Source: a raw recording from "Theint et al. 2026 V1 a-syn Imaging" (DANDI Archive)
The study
Lewy body dementias involve alpha-synuclein aggregates in cortical neurons and impaired visual perception. The authors inject the primary visual cortex (V1) of Thy1-jRGECO1a mice with alpha-synuclein pre-formed fibrils, which seed aggregates, or a control solution, and image the awake mice through a cranial window over the following months.

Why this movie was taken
It is one of many recordings of spontaneous and visually evoked activity, not chosen for what it shows. The mouse is awake and head-fixed before a black screen, 5 months after injection; the file does not say which injection it got. The field is in upper layers of V1. jRGECO1a, a red calcium indicator, brightens in neurons and their processes when they fire; aggregates are not reported. Left: fluorescence. Right: rise above baseline (dF/F, black 0%, white +93%) in the same field; faint flickering grain is photon noise. The excerpt covers 59.6 s in 150 frames, each averaging 4 raw frames taken at 10 Hz (0.4 s per frame), so faster events are blurred. Pixels are 1.1 µm. Frames are aligned sideways; motion in depth remains. Contrast is set per movie; orientation may be rotated or mirrored.

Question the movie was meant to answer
Without visual stimulation, which neurons and processes in this field change in calcium signal, when, and how often?

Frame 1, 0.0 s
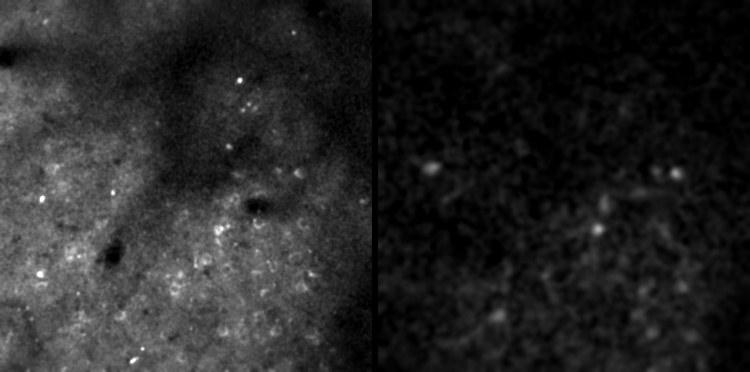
This is a living patch of upper-layer V1, where excitatory neurons receive input through their dendrites and fire, letting calcium in through voltage-gated channels. jRGECO1a binds that calcium and brightens, outlasting the spikes because calcium clears slowly, so each 0.4 s frame reports recent firing rather than single spikes. Many cell bodies appear as small rings, as expected when the indicator stays largely out of the nucleus, set in a diffuse haze of dendrites and axons. The round dark gaps are probably blood vessels cut across, and the broad dim band probably the shadow of a larger surface vessel, so silence there is weak evidence of inactivity.

With a black screen, firing must come mostly from ongoing cortical activity and the animal's internal state. The recording asks which cells take part and how often; it cannot show aggregates or say whether this mouse received fibrils.

At the start, activity is sparse. A few compact sources are moderately above baseline, three of them matching cell-body-sized structures, while faint streaks nearby may be active dendrites. Most ringed cells stay near baseline. Several of the brightest resting puncta show no rise, so they are probably stored indicator or autofluorescent material rather than firing cells.

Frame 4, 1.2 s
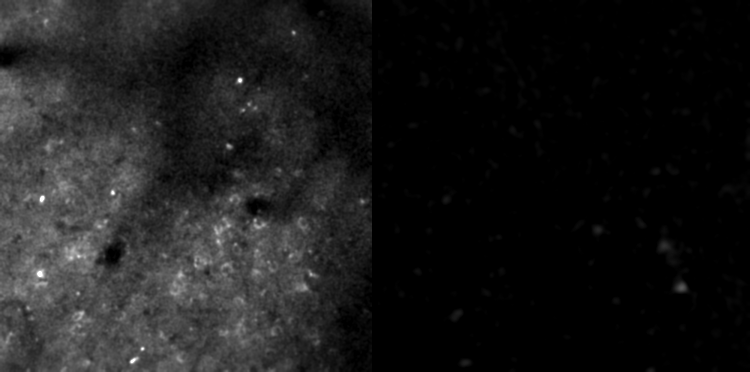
A short, staggered burst of firing passes through a few neurons, then the patch falls nearly quiet. The cell beside the central vessel, already active at the start, peaks at 0.4 s and has halved by 0.8 s. A neuron nearer the field's edge brightens strongly by 0.4 s, stays high at 0.8 s and is mostly dim by 1.2 s, suggesting that it fired later or longer. A curved process lights up with it, probably a dendrite carrying calcium from back-propagating spikes. A ringed cell on the opposite side also joins at 0.4 s, while several sources active at the start fade.

In anaesthetized Thy1-jRGECO1a mice the signal halves about 0.15 s after activity ends (PMC6181368), so declines lasting a second probably include a few last spikes as well as calcium extrusion. The surrounding haze also drops below its earlier level, so dendrites and axons probably quieted together, perhaps as shared cortical drive ebbed. Resting puncta stay sharp and in place, so tissue motion does not account for the dimming.

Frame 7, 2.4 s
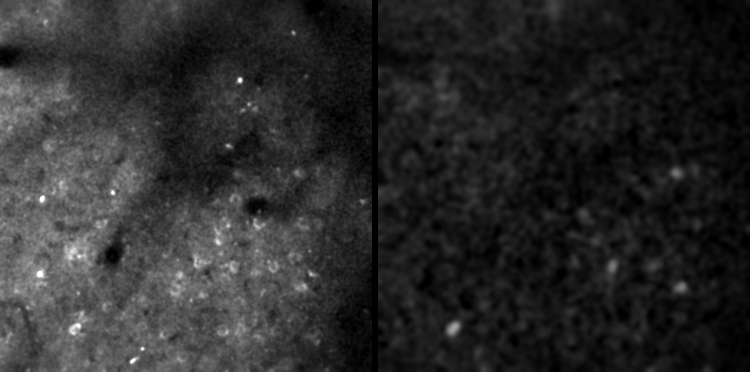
After about a second of near-silence, a second round of sparse firing begins, mostly in different neurons. At 2.0 s, two neighbouring ringed cells below the central vessel brighten strongly together, along with a cell toward the field's edge and a ringed cell on the opposite side. The neighbours fall steeply by 2.4 s, which fits a brief burst, while the opposite cell stays high, so its firing probably lasted longer. By then the cell beyond the central vessel that was active at the start has risen again from baseline, and the edge neuron that was still fading at 1.2 s has also brightened anew. These are the first clear repeats.

The haze rises too, extending into areas with no obvious active cell bodies. Dendrites and axons are probably receiving renewed shared input, perhaps linked to arousal. Resting puncta and vessel margins keep their places and sharpness, so tissue motion is a poor explanation for either the haze or the differently timed flashes.

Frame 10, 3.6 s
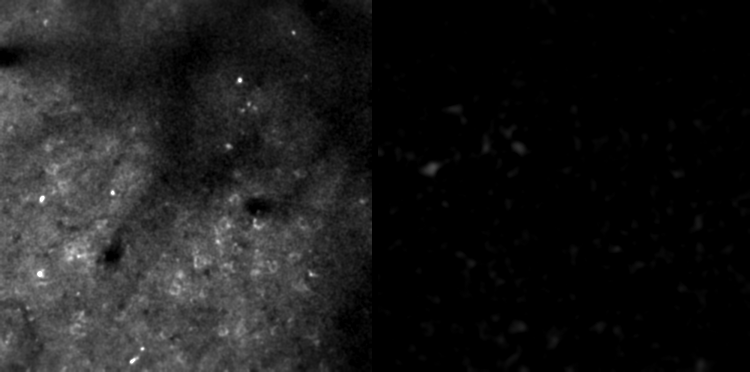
The second round of firing peaks and then dies away, with neurons again joining at different times. At 2.8 s the cell beyond the central vessel, only modestly raised at 2.4 s, becomes the brightest in the field, with a faint process beside it that may be its dendrite. A ringed cell lower in the patch also brightens, while the opposite cell has already dropped steeply. The neuron near the edge stays raised through 3.2 s, so it probably fired longer or more than once. The surrounding haze is still high at 2.8 s, consistent with a brief rise in shared input.

By 3.2 s the remaining cells are dimming, as expected when firing stops and calcium is cleared. At 3.6 s cells and haze fall to baseline together. The resting puncta, vessel margins and quiet rings remain sharp and in place, so this is probably a real lull rather than a change of imaging plane. Two faint sources on the opposite side are slightly raised, perhaps by weak firing.

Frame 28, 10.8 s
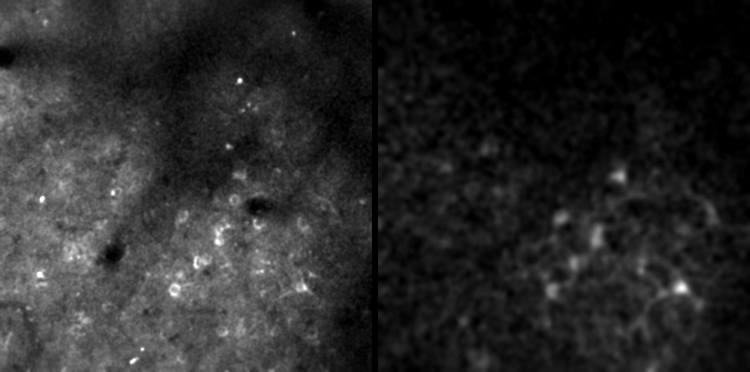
The network moves from scattered, mostly single-cell firing to its broadest co-activation so far. One cell body on the opposite side breaks the lull with two strong bursts, peaking at 4.0 and 5.2 s, and stays weakly active until about 7 s. Others then flash elsewhere: the cell beyond the central vessel at 6.0 s, its third episode, one lower in the patch at 6.8–7.2 s, and one below the vessel at 8.0–8.8 s. Most are dim about a second later, as expected after brief bursts.

After near-silence at 9.6 s, two or three low cells lead at 10.0–10.4 s, and by 10.8 s at least six cell bodies around and below the vessel are raised together. The brightest is the edge neuron of the first rounds; it shows branching processes, probably dendrites invaded by back-propagating spikes. A long curved process nearby cannot be assigned to a cell.

Haze rises most around these cells and little across the vessel shadow, suggesting shared local input, perhaps with arousal.

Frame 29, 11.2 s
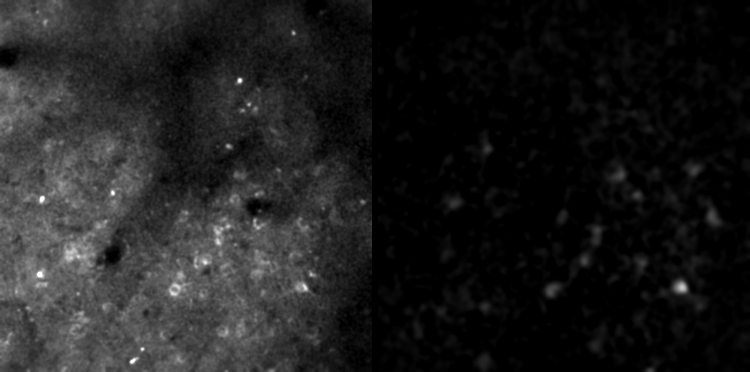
The shared burst is already breaking up, and calcium is falling in nearly all the neurons that rose together. Most of the chain of cell bodies below the vessel loses much of its signal within 0.4 s, although the cell at its lower end keeps most of its rise, as expected if it fired slightly later. The brightest neuron also remains strongly raised, so it probably fired more spikes or later ones.

That neuron's branching processes have almost vanished, as has most of the long curved process nearby. Resting puncta and quiet rings are as sharp as before, so these processes did not simply leave the plane. Thin dendrites have more membrane per volume than a cell body and can extrude calcium faster, which fits their earlier loss. The haze drops to baseline with them, consistent with ebbing shared input to the dendrites and axons of the patch. A few weak sources on the opposite side and near the edge are only slightly above noise.

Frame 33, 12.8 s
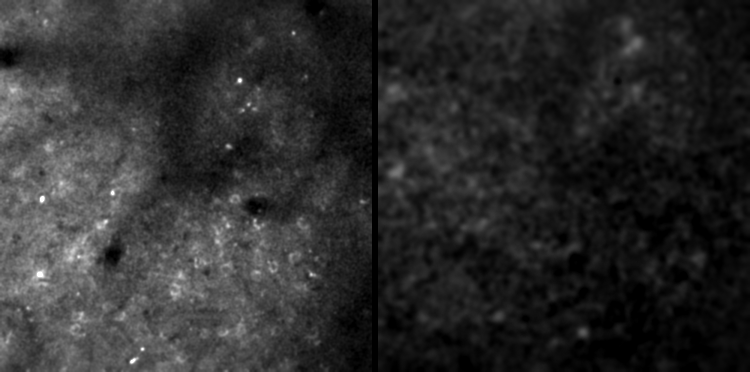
Firing passes to a new set of neurons, then the signal changes from discrete cells to diffuse haze. At 11.6 s two cells on the opposite side and one near the edge flash; at 12.0 s at least four cell bodies lower in the patch rise together, two strongly. This looks like a second, short co-activation by cells mostly outside the first, perhaps linked by a shared input. The earlier brightest neuron dims at 11.6 s but is slightly up again at 12.0 s, probably through renewed firing.

By 12.4 s these cells drop sharply while haze rises, first on the opposite side and across the vessel shadow, and stays high at 12.8 s. Vessels, resting puncta and quiet rings stay where they were, so the cells' silence is probably real and the haze is not displacement. In mouse V1, neuropil signals fluctuate coherently over at least 200 µm (PMC5519560), so the haze is probably calcium in many axons and dendrites, partly out of focus. A change in blood volume could also alter brightness field-wide.

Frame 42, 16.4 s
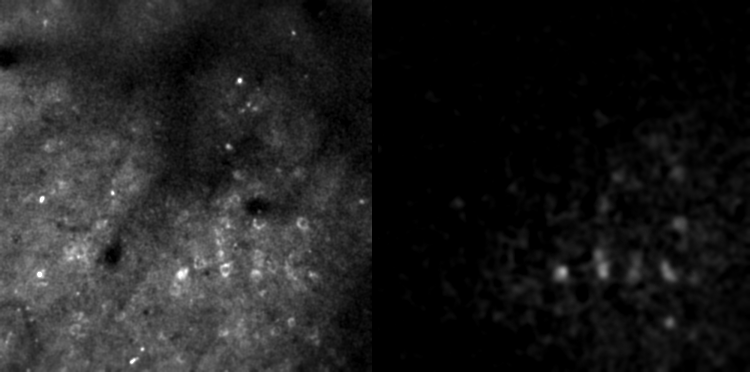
Firing turns over through several small groups of neurons, then converges on the patch below the central vessel, where the 10.8 s burst occurred. At 13.2 s a cell beside the smaller vessel and one low on the opposite side flash strongly together; by 13.6 s both are fading while cells near the edge and low in the patch are raised. The lowest was already faintly up at 12.8 s. An elongated streak beside the vessel-side cell may be its dendrite. Others follow at 14.0 s. One ringed cell is raised at 14.4 and 15.2 s, dipping slightly at 14.8 s while another nearby flashes. By 16.0 s a cell deeper in the patch brightens, and at 16.4 s it and at least four other cell bodies are raised together, suggesting that shared local input has recruited this area again.

Haze ebbs over seconds while individual cells keep flashing, consistent with a neuropil wave that faded independently of them. At 16.4 s the opposite side is back at baseline and haze remains only around the active patch, so this co-activation is local.

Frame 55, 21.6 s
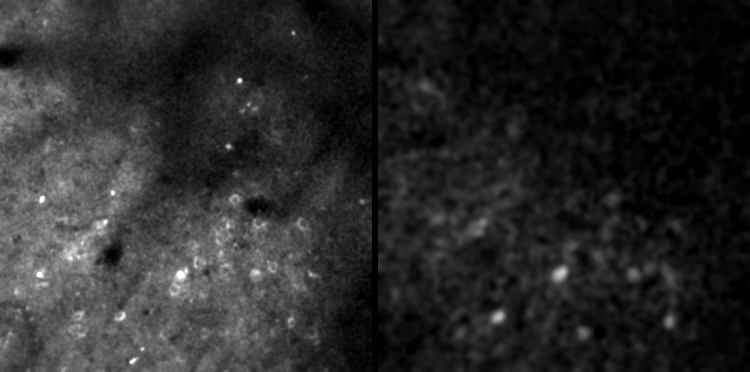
The co-activation below the central vessel grows before it breaks up, and after a lull new groups of neurons take turns firing. At 16.8 s at least seven cells are raised, four of them strongly, while haze stays confined to the patch. By 17.2 s most are falling, but the brightest member of the group is still high and a cell near the edge peaks. By 18.0 s both have fallen steeply and a ringed cell low in the patch dominates. It dims at 18.4 s and partly recovers at 18.8 s amid near-silence, so it probably fired again rather than only clearing calcium.

A cell below the central vessel flashes at 19.6 s and a small cluster around it by 20.0 s. By 20.8 s activity includes a cell beside the smaller vessel and another lower down. At 21.6 s this lower cell is brighter still, and the 16.4 s neuron and edge cell rise strongly again, showing that single neurons can rejoin after several seconds.

Haze rises modestly at 20.0 s, ebbs and returns at 21.6 s, strongest around the smaller vessel, consistent with renewed shared input.

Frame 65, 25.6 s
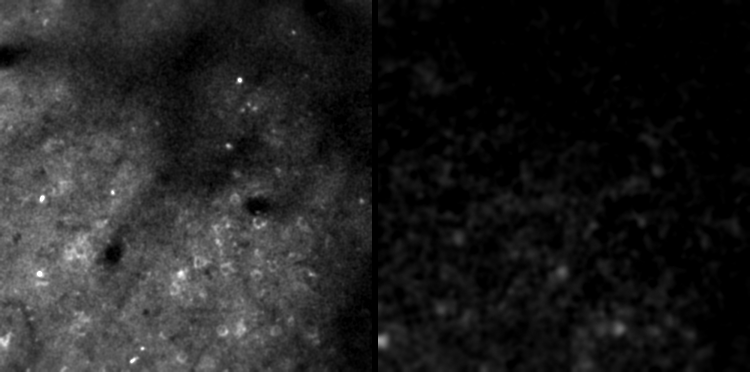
The new firing grows into the broadest co-activation so far, then narrows to two neurons and passes to a pair lower in the patch. At 22.0–22.4 s eight or more cells are raised on both sides of the smaller vessel and below the central one, within moderate haze. The 16.4 s neuron and a cell further along burst longest: both sit near the display ceiling until 23.2 s, while most others fade by 22.8 s. Their parallel rise and fall fits shared input, though it does not show that they are connected. Ringed cells beside the central vessel and the smaller vessel peak at 22.4 and 22.8 s.

The two are fading by 23.6–24.0 s. By 24.4 s two adjacent ringed cells lower down have fired together with a weaker cell nearby; the pair dims over the next second. Haze falls along with this activity, so shared drive has probably ebbed.

At 25.2 s a cell body with a tapering process, cut by the field's edge, flares and has nearly halved by 25.6 s. The tissue around it does not move, so this is probably firing.

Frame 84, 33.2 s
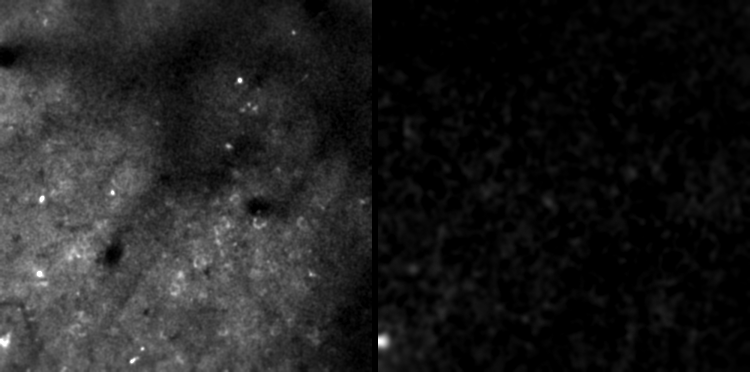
The network fires one more strong co-activation, then settles into sparse, weaker firing and near-silence. A low cell leads at 26.4 s together with the two neurons that burst longest at 22–23 s. By 26.8 s at least five are raised, most strongly a ringed cell against the central vessel and the member of that pair directly below it. Haze stays low, so this synchrony comes with little broad neuropil activity and may reflect input to a selected few cells. A cell beside the smaller vessel joins at 27.2 s and peaks at 27.6 s; by 28.0 s only it and the low cell are clearly raised. A ringed cell lower down rises modestly at 29.6 s, a stronger one on the opposite side at 30.0–30.4 s, and two neighbours near the central vessel at 30.8 s.

At 32.0 and 33.2 s almost no cell is raised, although resting structures stay sharp, so shared drive has probably ebbed. The exception is the neuron at the field's edge: after a brief flash at 29.6 s it brightens strongly again from 32.8 s, without moving.

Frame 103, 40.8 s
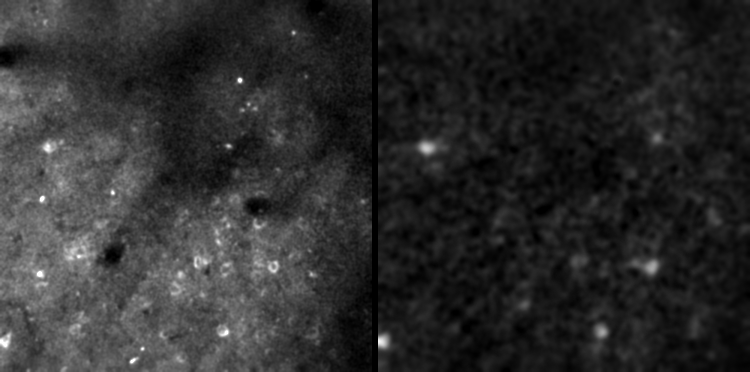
Firing resumes as small groups taking turns, while one neuron stays bright throughout. The edge cell remains strongly raised from 33.2 to 40.8 s with only brief dips and without moving, so it probably fires for seconds on end or is slow to remove calcium. On the side opposite the central vessel, two sources rise by 34.4 s and one outlasts the other at 35.6 s. A close neighbour of the briefer one then bursts strongly at 36.8–38.0 s. At 37.2 s a ringed cell toward the opposite edge flares with it, and thin curved processes light up near that cell, probably dendrites. The two neighbours are active together at 38.4 s, then the first leads at 39.6 s and the second at 40.8 s; their overlap suggests partly shared input.

At 38.8–39.2 s at least six cells below the central vessel rise briefly, including the two that burst longest at 22–23 s. By 40.8 s a ringed cell there and one lower down are bright. Haze is then raised field-wide, even in the vessel shadow; resting structures stay put, so it probably reflects neuropil activity.

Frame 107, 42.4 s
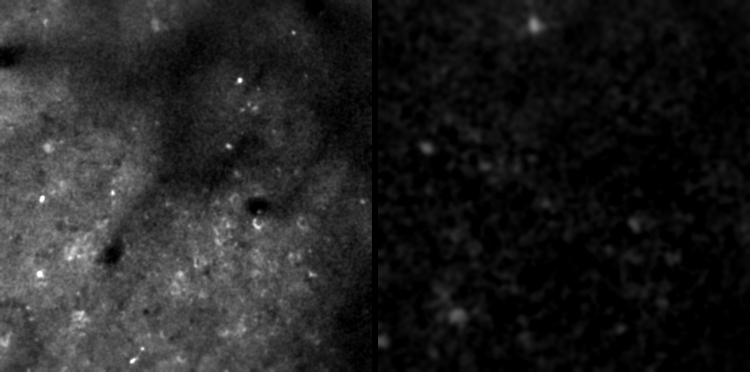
The small-group firing below the central vessel collapses, and activity passes to a few scattered neurons elsewhere. At 41.2 s the bright ringed cell below the vessel is joined by its immediate neighbour, while the ringed cell lower down stays high. By 41.6 s all three have lost most of their signal and the haze has about halved. Quiet rings and resting puncta stay sharp, so the plane has not changed. With a half-decay near 0.15 s in anaesthetized mice carrying this transgene (PMC6181368), such a drop within one frame is what clearance should look like once firing stops together.

The second cell of the alternating pair dims by 41.6 s, flashes again at 42.0 s with little haze, then fades, consistent with another brief burst. At 42.4 s a source beyond the broad vessel shadow and one on the opposite side, low beyond the smaller vessel, brighten, probably through firing.

The edge neuron at last fades, in place and over about a second, as its long activity ends and calcium is cleared.

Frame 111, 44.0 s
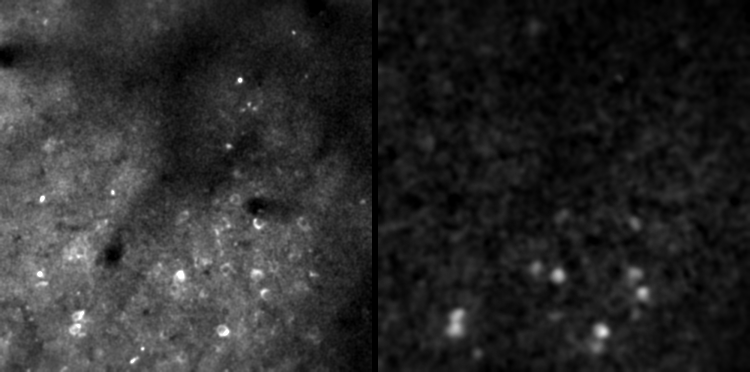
After a lull of less than a second, the network fires another broad co-activation, recruiting cells in stages. The two 42.4 s sources behave differently: the one beyond the vessel shadow fades over 1.6 s, slowly enough that it probably kept firing at a falling rate, while the one low on the far side of the smaller vessel is gone by 42.8 s. That cell then leads the next round, flashing strongly at 43.6 s with a low neighbour and two weaker cells below the central vessel. By 44.0 s those companions have faded, and the leader's immediate neighbour has joined it. At least five other cell bodies below the vessels are also raised, suggesting shared input reaching a selected set in quick succession. They include both neurons that burst longest at 22–23 s.

Haze returns only modestly. The active rings stand out because calcium brightens the cytoplasm around their nuclei; several rings near the central vessel stay close to baseline and look unchanged, so the plane is stable and the lull at 43.2 s is probably real.

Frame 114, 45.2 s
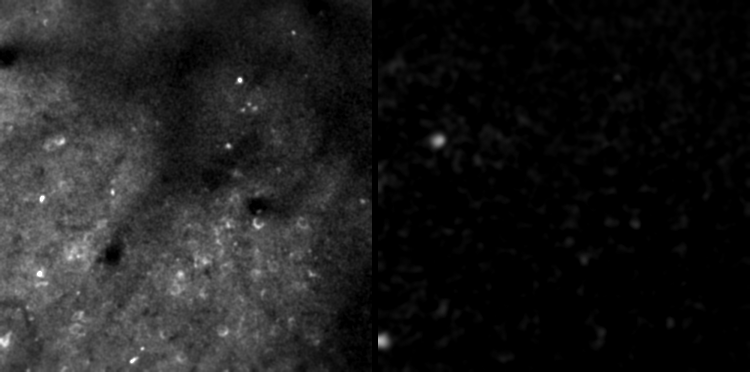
The broad co-activation breaks up cell by cell, and firing passes to a few neurons elsewhere. By 44.4 s most of the recruited cells, including the leading pair, have lost much of their signal, while the ringed cell low in the patch stays bright before fading over the next 0.8 s. It probably fired later or longer, since shared clearance alone would have dimmed them together. The ringed cell against the central vessel, which led the 26.8 s burst, keeps rising until 44.8 s, when a neighbour briefly joins it; both are nearly at baseline by 45.2 s.

The first cell of the alternating pair on the opposite side then flashes against almost no haze. This suggests selective input to that neuron after shared drive has ebbed. Resting structures stay sharp, so the quiet around it is probably real.

The edge neuron brightens again at 44.8 s and stays high at 45.2 s, with its outline and surroundings in place, so this is probably a further bout of firing.

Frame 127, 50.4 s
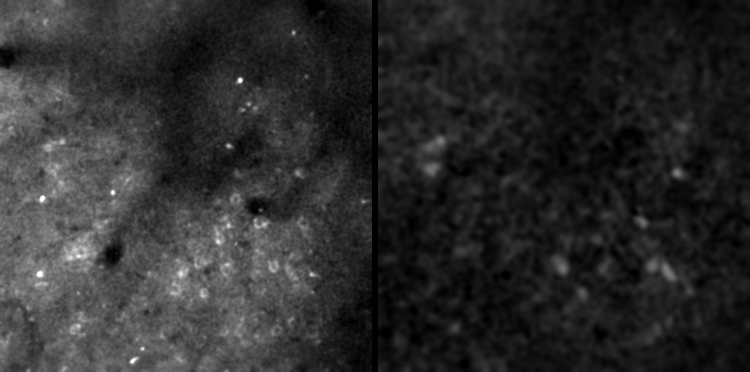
Firing keeps passing between small groups, then, after more than a second of silence, several neurons light up again as haze spreads. At 46.0 s a neuron low near the border flashes. An adjoining streak peaks at 46.4 s and is nearly gone by 46.8 s while the cell body is still raised, as expected of a thin dendrite that clears calcium faster; its later onset leaves open a second cell cut by the border. The opposite-side neuron dims at 46.0 s, then stays bright from 46.4 to 48.0 s, so it probably fires repeatedly. Below the central vessel a ringed cell peaks at 46.4 s, then a looser group of moderately raised cells, mostly low in the patch, appears at 47.6 s.

Near-silence at 48.8–49.6 s suggests that shared drive ebbed. At 50.0 s that opposite-side neuron, a source near it and a few lower cells fire while haze begins across the vessel shadow; by 50.4 s it covers the field. A paired mark at the vessel wall fits a displacement well under a micrometre, too small to produce the haze, which probably reflects neuropil activity.

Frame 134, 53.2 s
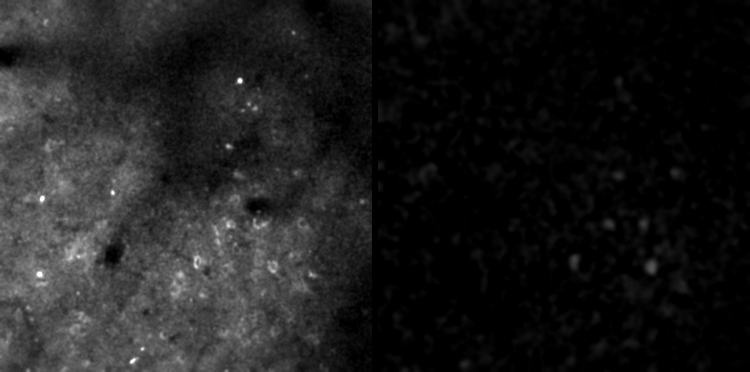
The haze-accompanied activity at 50.4 s resolves into a few distinct neurons, then shared drive ebbs over about two seconds. At 50.8 s the second cell of the alternating pair flares, shortly after its partner, together with a ringed cell below the central vessel, while a ringed cell low on the far side of the smaller vessel joins more weakly. The cell below the vessel loses more than half its signal by 51.2 s and most by 51.6 s, as after a brief burst, whereas the opposite-side cell stays high at 51.2 s and fades only by 52.4 s, so it probably fired longer. These flares show that real recruitment accompanied the 50.4 s haze.

Haze declines in steps as these cells quiet, which fits falling neuropil input. By 52.8 s two small sources near the central vessel are weakly raised. At 53.2 s a few ringed cells below it show slight rises while the rest of the field is dark. Resting structures look the same, so these are probably weak or beginning calcium signals rather than a change of plane.

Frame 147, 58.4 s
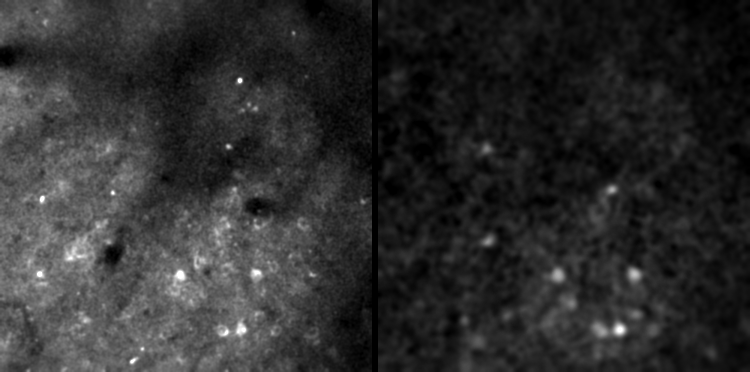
The network fires two small, locally clustered rounds separated by a lull. By 53.6 s one ringed cell below the central vessel that had been slightly raised at 53.2 s is bright; at 54.0 s it stays high, another is moderately raised, and a different cell nearby flashes. By 54.8 s the ringed cell has faded and a cell beside it has joined, while an opposite-side source flashes; a cell beside the central vessel follows at 55.6 s.

Near-silence at 56.4 and 56.8 s suggests that shared drive ebbed. After a brief opposite-side flash at 57.2 s, a low ringed cell rises slightly from 57.6 s, and by 58.4 s it is raised with its brighter neighbour, two cells higher up, one beside the central vessel and weaker opposite-side sources. The two higher cells are the neurons that burst longest at 22–23 s and rose together again at 26.8, 39.2 and 44.0 s, which points to a recurring shared input. Haze rises field-wide, even in the vessel shadow, while resting structures stay put, so neuropil activity probably rises with the cells.

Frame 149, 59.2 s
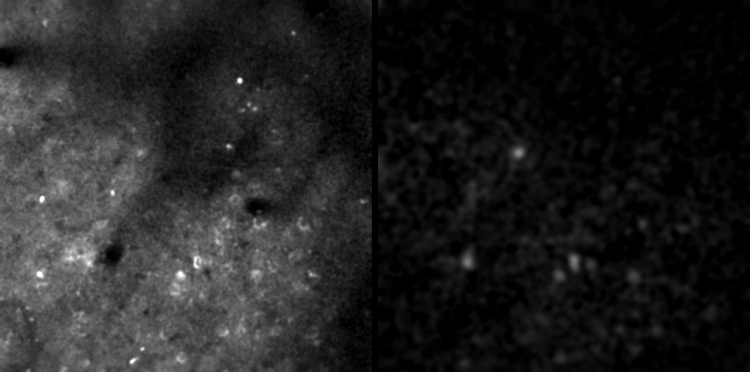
The co-activation breaks up cell by cell as shared drive probably ebbs. The low pair loses signal first: by 58.8 s the brighter neuron has dropped steeply and its neighbour has almost vanished, while the two higher cells hold nearly all theirs. These two fade together only by 59.2 s, so they probably fired longer or later, since a uniform loss of focus would not dim the cells at such different times.

Haze falls in step, which fits quieting neuropil. By 59.2 s a few other sources are moderately raised: an elongated ringed cell between the two higher cells, faintly up at 58.8 s, one beside the smaller vessel and one on the opposite side near the vessel shadow. Selective new firing is likely. Quiet rings and resting puncta are unchanged, and the elongated cell had already flashed at 53.6 s, so refocusing need not be invoked.

Over the minute, sparse, changing groups have fired at intervals of seconds, with some neurons rejoining repeatedly.

